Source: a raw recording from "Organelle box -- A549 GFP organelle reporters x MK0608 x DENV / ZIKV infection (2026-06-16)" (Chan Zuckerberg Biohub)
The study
Live human A549 lung adenocarcinoma cells, each well carrying one GFP organelle marker and one mCherry virus reporter, are imaged with or without dengue or Zika virus, and with the viral replication inhibitor MK-0608 or its solvent DMSO.

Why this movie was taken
It is one of 16 fields of well C5 (Zika virus plus DMSO vehicle, no antiviral), part of a systematic collection; nobody chose it for what it shows. Top left: GFP-TOMM20 (mitochondrial outer membrane), a maximum projection that may not span the whole cell depth. Top right: label-free phase, one plane. Bottom left: mCherry reporter pAL17, a Zika translocation sensor; from general knowledge, not the record, such sensors are anchored in the endoplasmic reticulum and are designed to move to the nucleus when cut by the viral protease. Bottom right: merge, GFP green, mCherry magenta. Spinning-disk confocal, 0.353 µm per pixel, gamma 0.7, fixed contrast; bright parts can saturate. Only four frames, at 0, 6, 12 and 18 h after the first; filming began a few hours after virus was added, dose not given. Cells may move, divide or detach unseen between frames. Bleaching, drift and focus are uncorrected.

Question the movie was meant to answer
Do the reporter's location, the mitochondria and the cells' appearance change over 18 h in the Zika-infected, vehicle-treated well, and in which cells?

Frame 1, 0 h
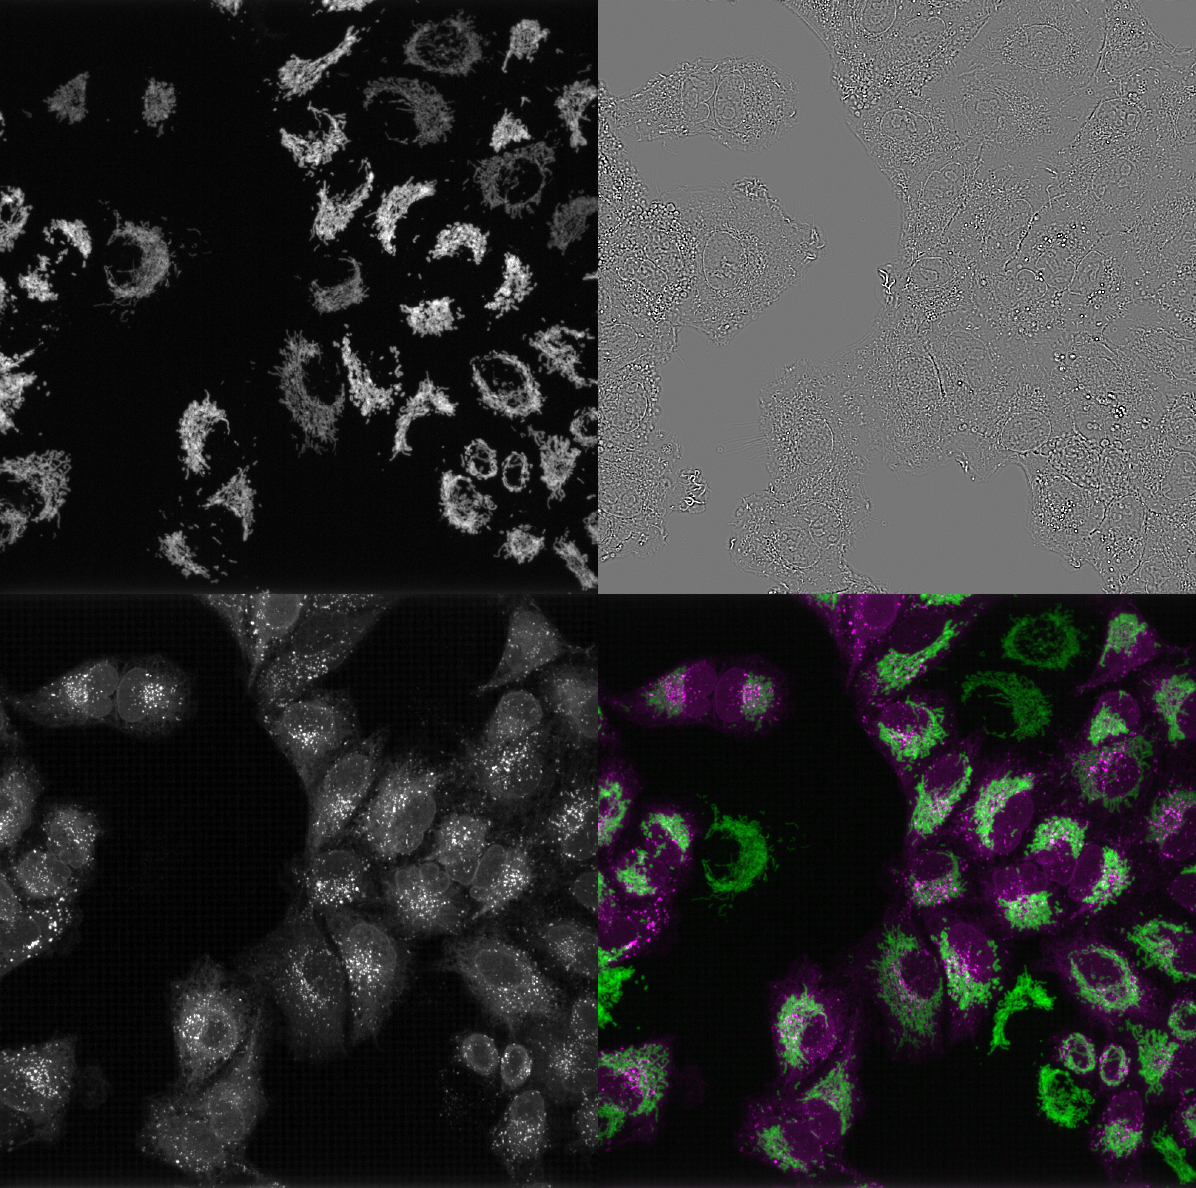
The system is a patchy sheet of A549 lung cells a few hours after Zika virus was added, with no antiviral to restrain replication. Zika is known to translate its genome as one polyprotein at the endoplasmic reticulum (ER), where the viral protease NS2B-NS3 cuts it and replication compartments form. pAL17 is meant to exploit that protease: while intact it should stay at the ER, and once cut its mCherry should enter the nucleus, as a similar ER-anchored sensor does for dengue and Zika proteases [PMC9640912]. TOMM20 tests whether the mitochondria, which contact the ER and support antiviral signalling, are remodelled.

At this point most cells look healthy: they are flat and attached, with ruffles at some free edges, and their mitochondria form dense threads and short rods, often in a crescent on one side of the nucleus. Dense round beads already line a few margins, notably of the reporter-positive cells behind the spread one at the gap, and a few nuclei are already lobed; neither can be assigned to infection. Two small neighbouring cells with mitochondrial rings are probably recent daughters. The reporter fills the cytoplasm faintly and collects in bright perinuclear puncta, perhaps lysosomes that accumulate acid-resistant mCherry. Many nuclei already carry a smooth, modest signal, so only a rise above this baseline would suggest cleavage. Several TOMM20-positive cells, including the spread one bordering the gap, show almost no reporter and could be infected without revealing it. Nothing yet identifies an infected cell.

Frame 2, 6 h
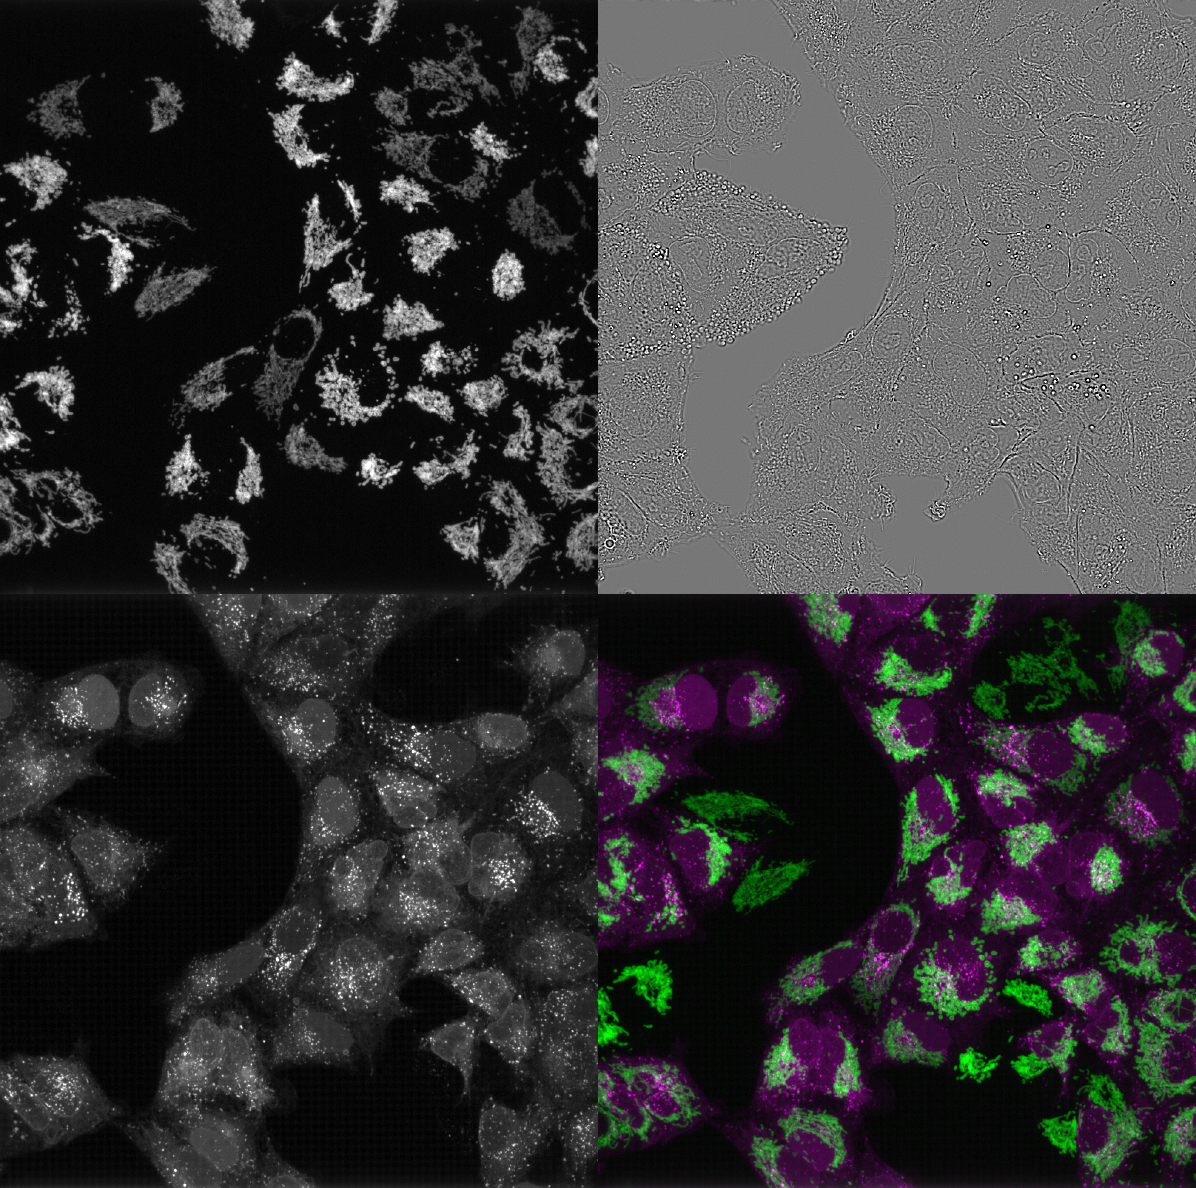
A few cells now hold more of the sensor's mCherry in their nuclei, which is what viral protease cutting should produce. It is clearest in one cell of the isolated pair at the gap: its nucleus, level with its cytoplasm at 0 h, has brightened by about half while the cytoplasm has dimmed, so it now stands about threefold above it. Its partner's nucleus, already brighter than its cytoplasm at 0 h, has barely changed, and the perinuclear puncta persist in both. Some nuclei within the sheet have brightened too, but others still match their cytoplasm. This fits early, uneven Zika polyprotein processing, but it is weak evidence: strongly filled nuclei cover only about 0.5% of the field, no more than the comparable signal in uninfected wells.

The reporter-poor cell bordering the gap has probably divided: two similarly dim, elongated mitochondrial masses now flank a reporter-positive neighbour. Dense round beads, perhaps blebs or retraction remnants, now line this cluster's free edges; at 0 h they marked only the cells behind it. Uninfected sheets carry similar beads, so they do not mark infection.

Mitochondria differ between cells. One mid-sheet cell has many rounded, ring-like mitochondria, suggesting fragmentation or swelling, while others keep threads; a few beads there at 0 h mean infection need not be the cause. Cells remain attached and have spread into the gaps, so no widespread death is evident.

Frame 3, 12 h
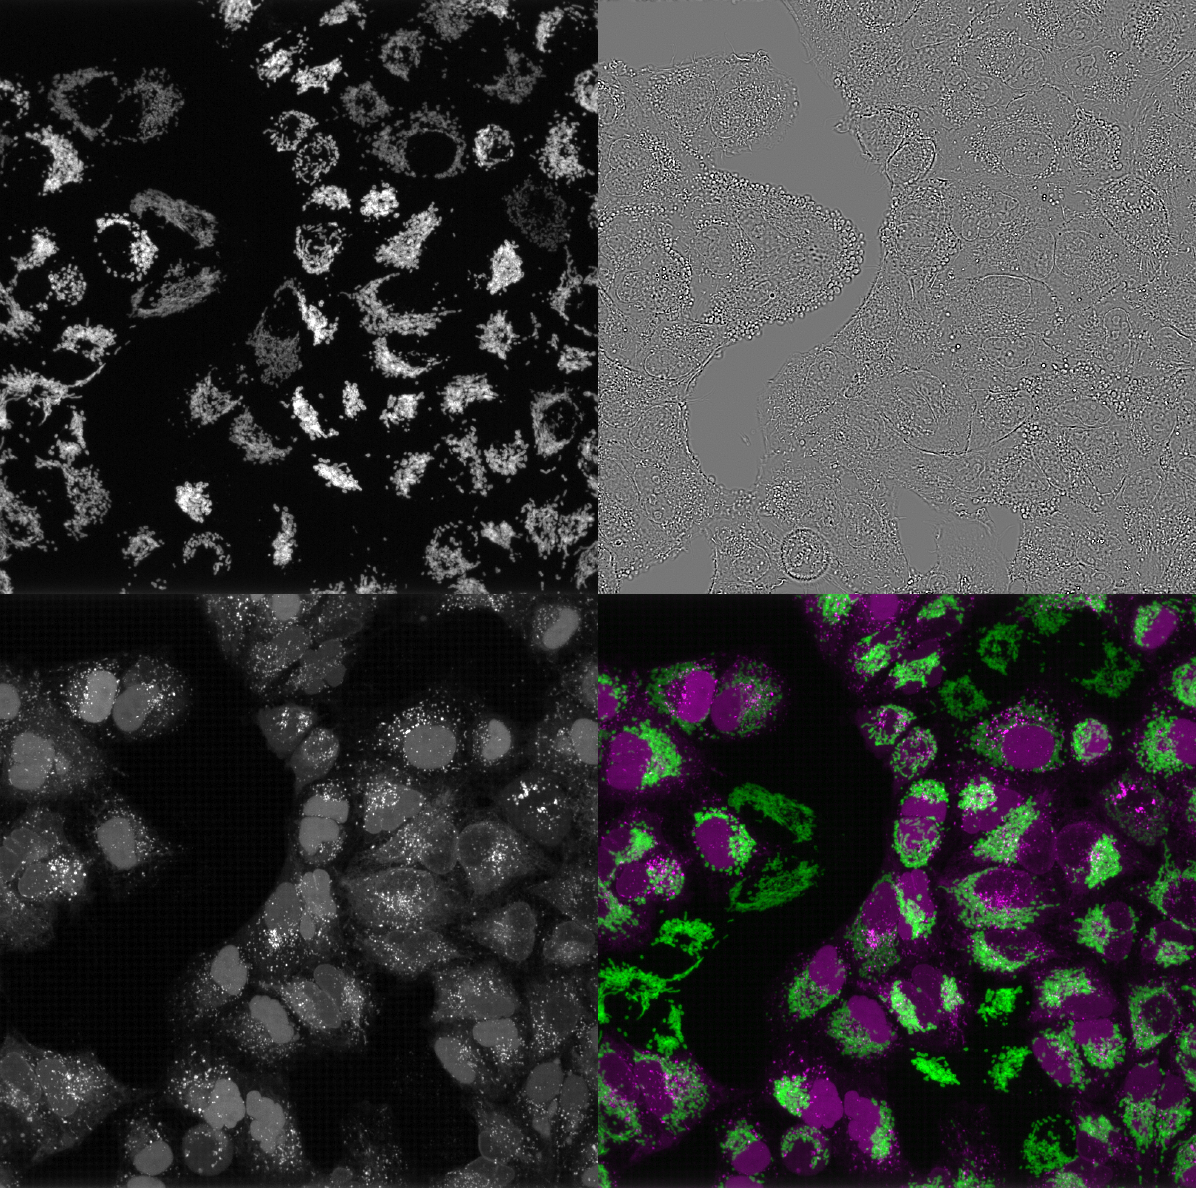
Nuclear accumulation of the sensor has spread through much of the sheet, as expected if Zika polyprotein processing is advancing in more cells. Strongly filled nuclei now cover about 3% of the field, several times the level in uninfected wells, so ordinary drift in reporter expression no longer explains it. In the isolated pair, the leading nucleus has nearly doubled in brightness and its partner has begun to follow. The reporter-positive cell between the two reporter-poor neighbours, whose nucleus barely stood out at 6 h, now has a clearly filled one and a dimmer cytoplasm. Some cells, including the large one at the lower left, still have weakly filled nuclei, so the response remains uneven.

Several filled nuclei, especially near the lower edge of the sheet and in the gap-edge cells, are now deeply lobed or indented. In other cells the Zika replication compartment bends the adjacent nucleus into a bean shape [PMC8699624], but a few nuclei here were lobed from the start.

Mitochondria have shortened into rods and beads in many cells. In that newly nuclear-positive cell, a compact mass has become a ring of beads around the nucleus, whereas its reporter-poor neighbours largely keep threads. This local pairing suggests a link with infection, but some strongly nuclear cells retain dense networks, and division or stress can also fragment mitochondria.

Two small rounded cells at the sheet edge are probably recent daughters; a round cell below could be mitotic or dying. Beaded margins have advanced into the gap, but most cells remain attached, so widespread death is not evident.

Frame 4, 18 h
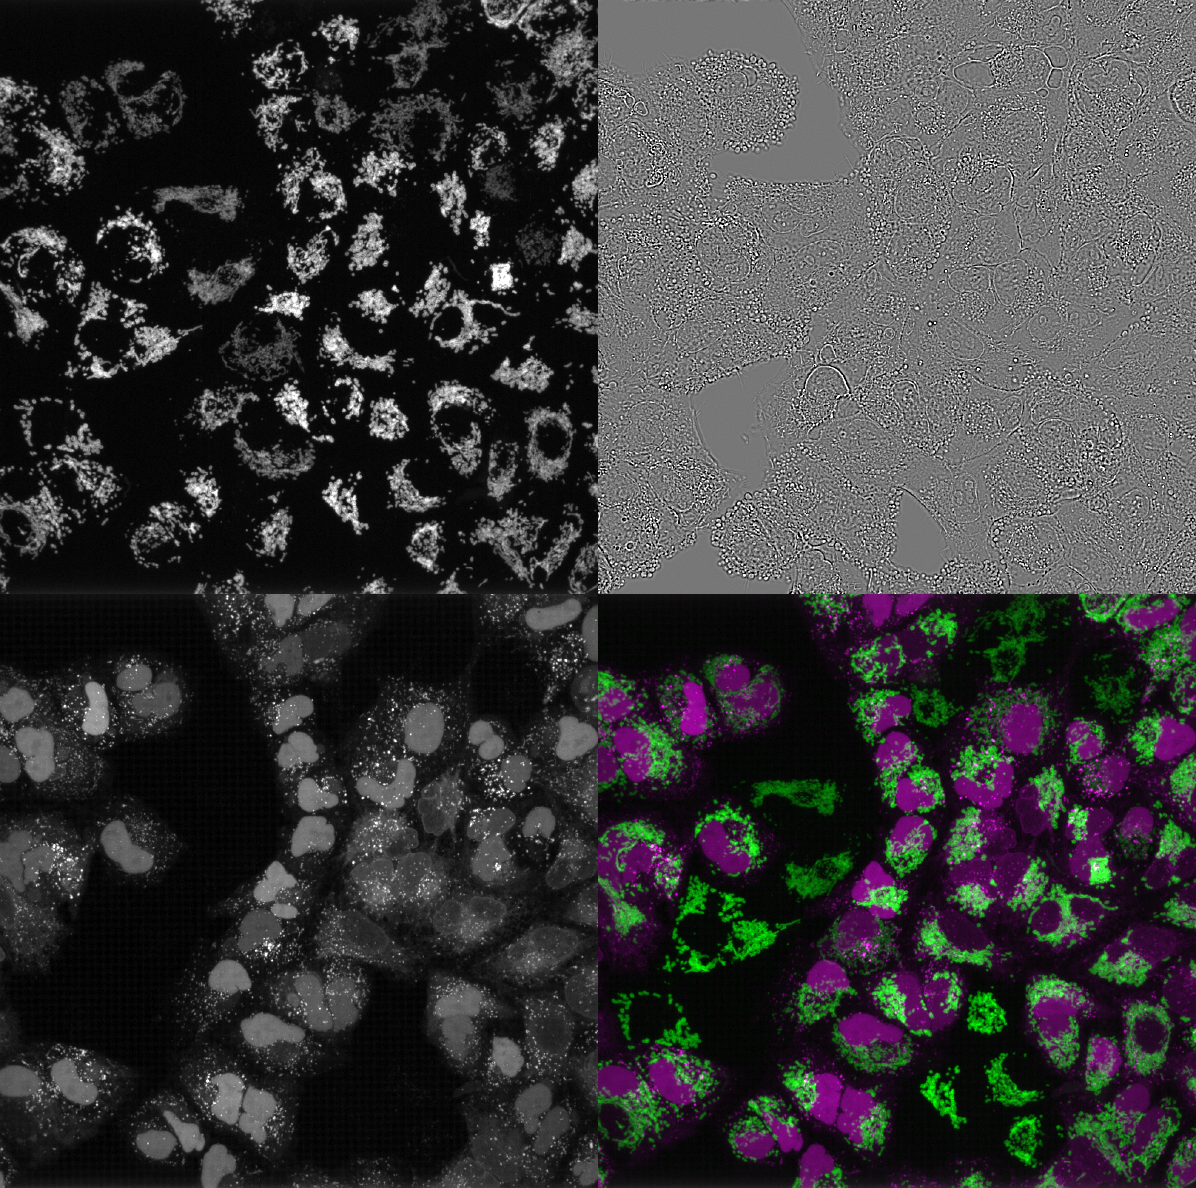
By 18 h, signs consistent with Zika protease activity extend to more cells: nuclei of the large lower-left cells, only weakly filled at 12 h, now hold clear sensor signal. Strongly filled nuclei cover about 7% of the field, against under 1% in uninfected wells and about 1% in Zika wells given MK-0608, which supports a need for viral replication. Many cells along the gap have filled nuclei above dim cytoplasm, while several in mid-sheet do not, so the response remains asynchronous.

Nuclear deformation, already evident at 12 h, now involves more cells: many sensor-filled nuclei, including that of the cell between the reporter-poor neighbours, are bean-shaped or indented. A Zika replication compartment and cytoskeleton gathered around the nucleus [PMC8699624, PMC10766649] would press on it this way; that is probable here, though crowding or the lobing some cells had at the start could contribute.

Mitochondrial beads and short rods remain widespread and have shortened further across the field, while the reporter-poor neighbours still keep finer threads. However, among the reporter-negative cells left of the lower gap, where dense clumps and threads were seen at 12 h, at least one now has a ring of separate beads, so it may be infected unseen or simply stressed.

The reporter-poor cluster has reached the sheet opposite and open gap is down to about 6% of the field; uninfected cells also close theirs, so this is ordinary spreading. Smooth-walled clear spaces have appeared beside reporter-poor cells at the sheet's upper part, either vacuoles or pockets between cells. Cells mostly stay attached. The round cell below is no longer evident; whether it divided, flattened or detached is unresolved.

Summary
Zika virus makes one polyprotein at the ER. Its protease should also cut the ER-anchored sensor pAL17, releasing mCherry to the nucleus. At 0 h, a few hours after virus was added, the A549 cells were mostly flat, with threadlike mitochondria, cytoplasmic sensor, perinuclear puncta and modest nuclear signal. At 6 h a few nuclei had brightened, clearest in one cell of the isolated pair at the gap, but the field still resembled uninfected wells. By 12 h many more had filled, including the cell between the two reporter-poor neighbours, whose mitochondria had become a ring of beads. By 18 h the large lower-left cells had followed. Strongly filled nuclei rose from about 0.3 to 0.5, 3 and 7% of the field, while cytoplasm dimmed around those followed, which favours relocation over increased expression alone. Indented nuclei became common from 12 h. Some mid-sheet cells remained unconverted, so the response was asynchronous. Mitochondria shortened into rods and beads in many cells, but not all. Cells kept spreading into the gap and mostly stayed attached, so the sensor responded without widespread visible death.

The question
The movie answers it partly. Sensor location changes clearly: faint and equivocal at 6 h, plain at 12 h and strongest at 18 h, in many but not all reporter-positive cells. A second field of this well behaves the same way, two uninfected fields stay below 1%, and two fields of a Zika well given MK-0608 reach only about 1% at 18 h, with some filled nuclei. That links the change to viral replication, though each condition is a single well. Mitochondria change less consistently: their typical length across the field falls from about 5.2 to 4.4 µm, while uninfected fields hold at 5.0 to 5.5 µm; one MK-0608 field holds too, but the other falls to 4.6 µm. Some sensor-positive cells keep networks and at least one reporter-negative cell fragments. Indented nuclei become common from 12 h. Beaded margins and gap closure also occur in uninfected cells, so they are not signs of infection. Without a viral stain, reporter-poor cells cannot be scored for infection, and six-hour gaps prevent secure tracking of many cells.

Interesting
1. Indented or lobed nuclei, sometimes paired, are common among sensor-filled cells at 12 and 18 h. A Zika replication compartment is known to bend the neighbouring nucleus into a bean shape [PMC8699624], and cytoskeleton gathers around the nucleus [PMC10766649]. A few nuclei were lobed at 0 h, so overlapping daughters, failed division or crowding could contribute. Confidence: high in the shapes, moderate in the cause. Test: stain DNA, lamin, viral NS3 and vimentin, with and without MK-0608.

2. Dense round beads line free margins: on the cells behind the reporter-poor one at 0 h, around that cluster at 6 and 12 h, then around one of the isolated pair at 18 h. They could be blebs, ruffles or retraction remnants. Uninfected cells show them too, which argues against a viral cause. Confidence: high in the beads, low in any link to infection. Test: film a membrane marker every minute beside uninfected wells.

3. At least one reporter-negative cell left of the lower gap beads its mitochondria, while the reporter-poor neighbours keep threads. Unseen infection, bystander signalling or stress could explain this. Confidence: moderate in the difference, low in its cause. Test: stain viral RNA after filming and relate it to mitochondrial length per cell.

